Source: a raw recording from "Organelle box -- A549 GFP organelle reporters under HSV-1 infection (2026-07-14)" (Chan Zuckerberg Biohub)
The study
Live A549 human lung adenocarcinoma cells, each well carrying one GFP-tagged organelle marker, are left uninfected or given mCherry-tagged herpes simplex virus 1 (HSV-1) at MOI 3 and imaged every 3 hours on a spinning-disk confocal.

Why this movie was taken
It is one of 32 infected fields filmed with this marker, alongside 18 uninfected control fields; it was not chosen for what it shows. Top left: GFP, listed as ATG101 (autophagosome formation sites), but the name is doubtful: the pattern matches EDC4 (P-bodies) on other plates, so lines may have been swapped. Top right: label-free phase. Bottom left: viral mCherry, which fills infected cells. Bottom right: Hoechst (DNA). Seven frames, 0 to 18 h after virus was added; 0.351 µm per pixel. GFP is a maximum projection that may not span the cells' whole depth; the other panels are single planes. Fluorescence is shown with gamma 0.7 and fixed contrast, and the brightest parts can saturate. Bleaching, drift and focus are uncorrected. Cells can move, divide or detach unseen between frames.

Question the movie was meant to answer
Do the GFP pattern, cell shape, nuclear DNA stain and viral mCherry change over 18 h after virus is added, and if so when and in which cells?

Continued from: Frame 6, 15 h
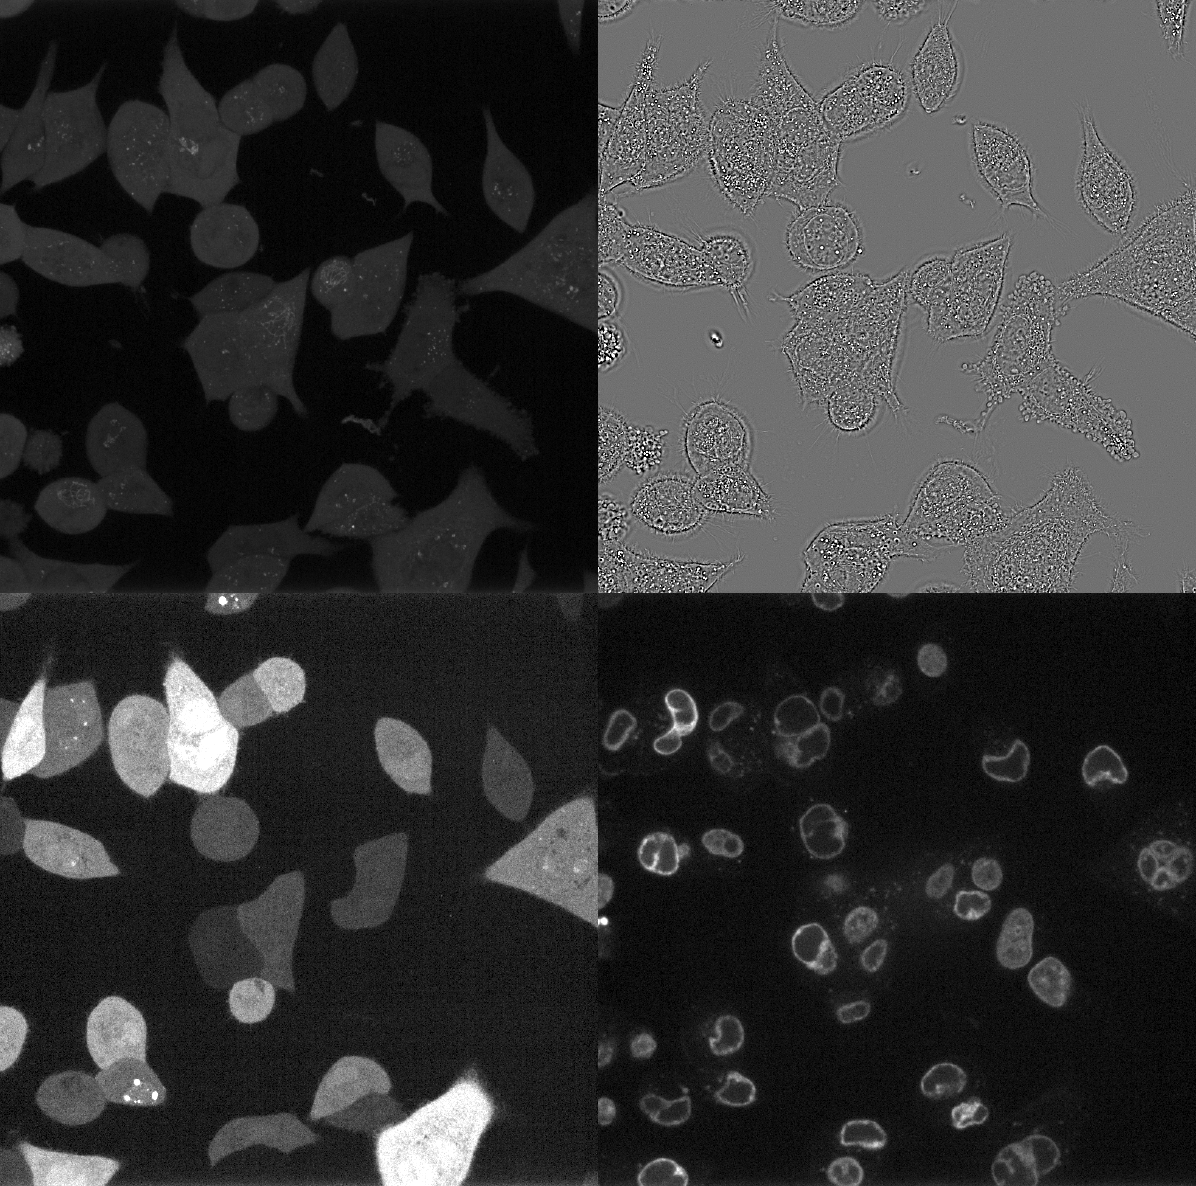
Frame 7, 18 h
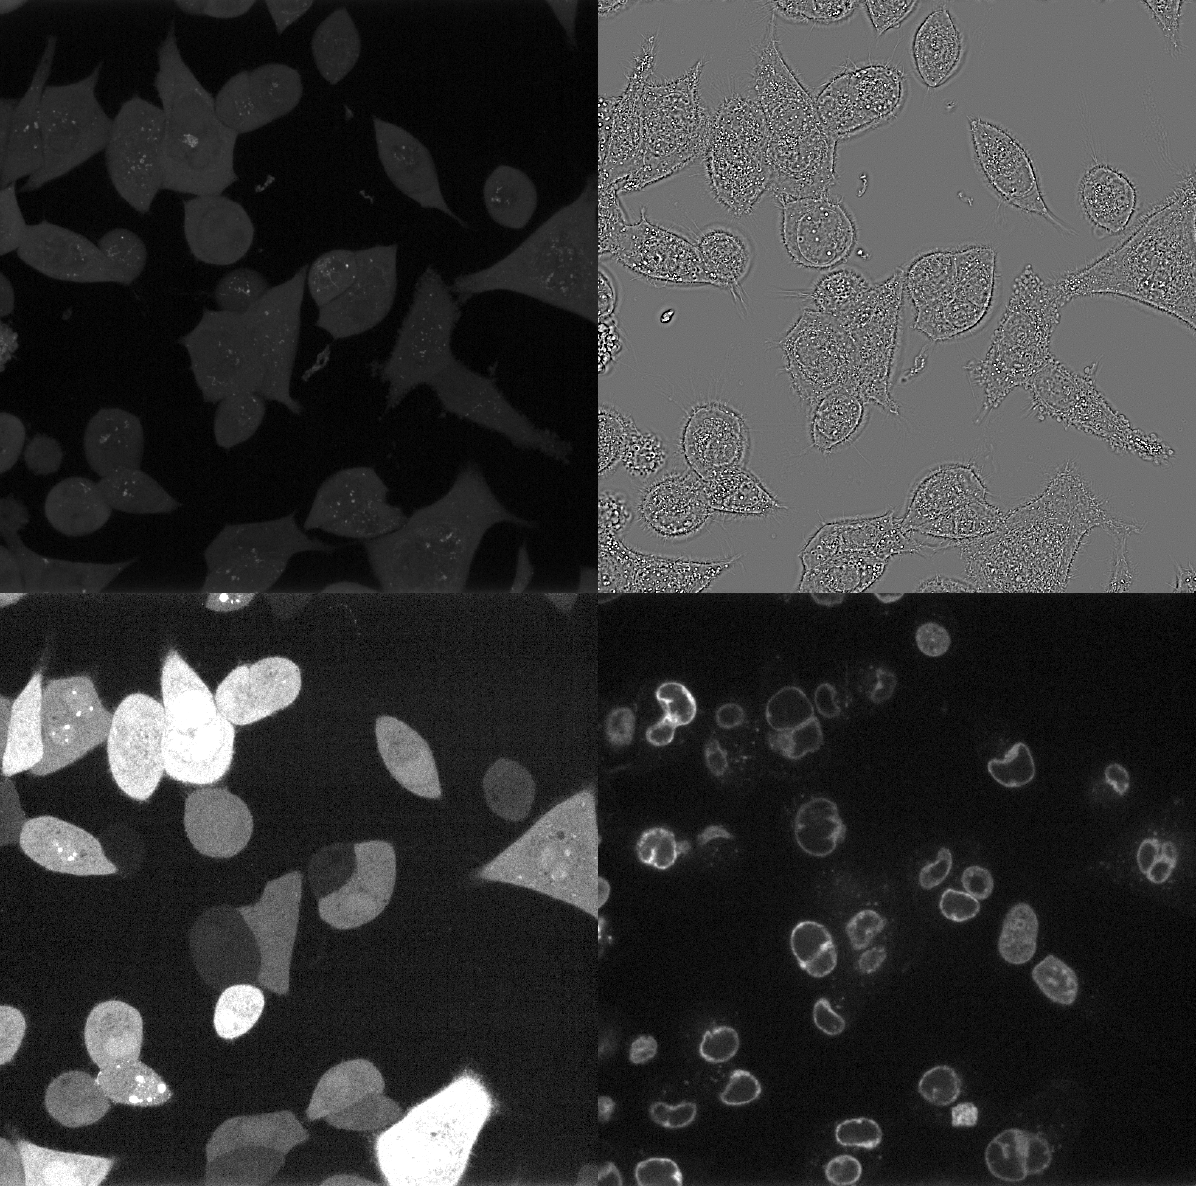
Infection still deepens. In the bean-shaped cell, the nucleus that was textured at 15 h has lost Hoechst from its centre, as expected if viral replication spread to both nuclei after the probable fusion. The adjoining pair in the upper island has also lost its sharp mCherry step: the signal is now nearly even across both, with a notch between them. Late fusion is possible, but a faint GFP step persists at their border, so the dimmer cell may simply have caught up.

New cells are still turning positive. The round cell beside the bean-shaped one and the one at the left spindle's tip now show faint mCherry, and their chromatin has become rim- or crescent-like; the tip cell's nucleus already had a hollow at 15 h, before clear reporter. Slow primary infection and spread from neighbours are both possible.

GFP strands have largely gone from the central group and one lower-left cell, so they can be transient, but they persist in that round cell. mCherry foci have multiplied in the left spindle and an upper-left cell, probably as aggregates. The right-hand spindle has rounded while still dim. The two spread cells at right remain mCherry-negative with textured nuclei. Most positive cells retain mCherry, so widespread lysis has not begun.

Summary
HSV-1 delivers its genome to the nucleus, expresses viral genes, and replicates DNA in compartments that displace host chromatin. These A549 cells pass through that programme asynchronously. At 0 and 3 h no mCherry was detectable. By 6 h five cells were positive, one only faintly, and the four clearest had nuclei with Hoechst left mainly as a rim. A second group followed by 9 h and most of the field by 12 h, probably slow primary infections. From 15 to 18 h signal deepened while a few more cells turned on, when spread from neighbours was also possible.

The island loosened and many cells rounded from 6 h, often before clear mCherry, though one later re-spread. Neighbours probably fused between 3 and 6 h (the pointed cell) and between 12 and 15 h (the bean-shaped cell). Curved GFP strands appeared in some cells from 9 h, and some had gone by 18 h. Two abutting spread cells at right kept textured nuclei and no mCherry. Most positive cells retained mCherry at 18 h, so widespread lysis had not begun.

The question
Yes for mCherry, chromatin and shape; only partly for GFP. mCherry and chromatin change from 6 h in the first cells, then in others through 18 h, while the two negative cells at right keep textured nuclei. Shape also responds: cell cover here falls from 61% to 36% of the field, whereas in two uninfected fields cells stay spread, divide and fill about 90%, so imaging stress alone does not explain the rounding. GFP forms curved strands in a subset of cells, not seen in those two controls. The fall in puncta at 3 h occurs in uninfected fields too and need not be viral. Diffuse GFP declines here to 18 h but not consistently in those controls; bleaching alone is thus a poor explanation, but the cause is unknown. The doubtful marker name prevents assigning any GFP change to autophagy or P-bodies, and three-hour gaps blur onset times.

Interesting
1. Chromatin displacement and reporter level are poorly coupled. The right-hand spindle had a rim-stained nucleus by 9 h with barely detectable mCherry, and was still dim at 18 h; the cell at the left spindle's tip had a nuclear hollow at 15 h before clear reporter. Viral DNA replication may proceed with weak reporter expression. I am moderately sure; ICP8 staining and viral DNA FISH with mCherry intensity, with and without a polymerase inhibitor, would test it.

2. Curved GFP strands are transient and can precede visible mCherry: at 15 h the densest lay in a round cell without clear signal, while those of the central group were largely gone by 18 h. They could be remodelled membranes or protein aggregates. Their presence is fairly certain, their identity unknown; confirming the line, then faster imaging with membrane markers or correlative electron microscopy, would help.

3. Cells probably fuse. Two neighbours with about 2.5-fold different GFP at 12 h became one bean-shaped cell with even GFP and mCherry and both nuclei by 15 h; its textured nucleus then hollowed by 18 h. I am fairly sure of this one, moderately sure of the pointed cell at 6 h, and unsure of the upper-island pair, where mCherry evened out but a faint GFP step remained. Membrane labelling, photobleaching across a pair, or blocking viral gB or gD would test it.

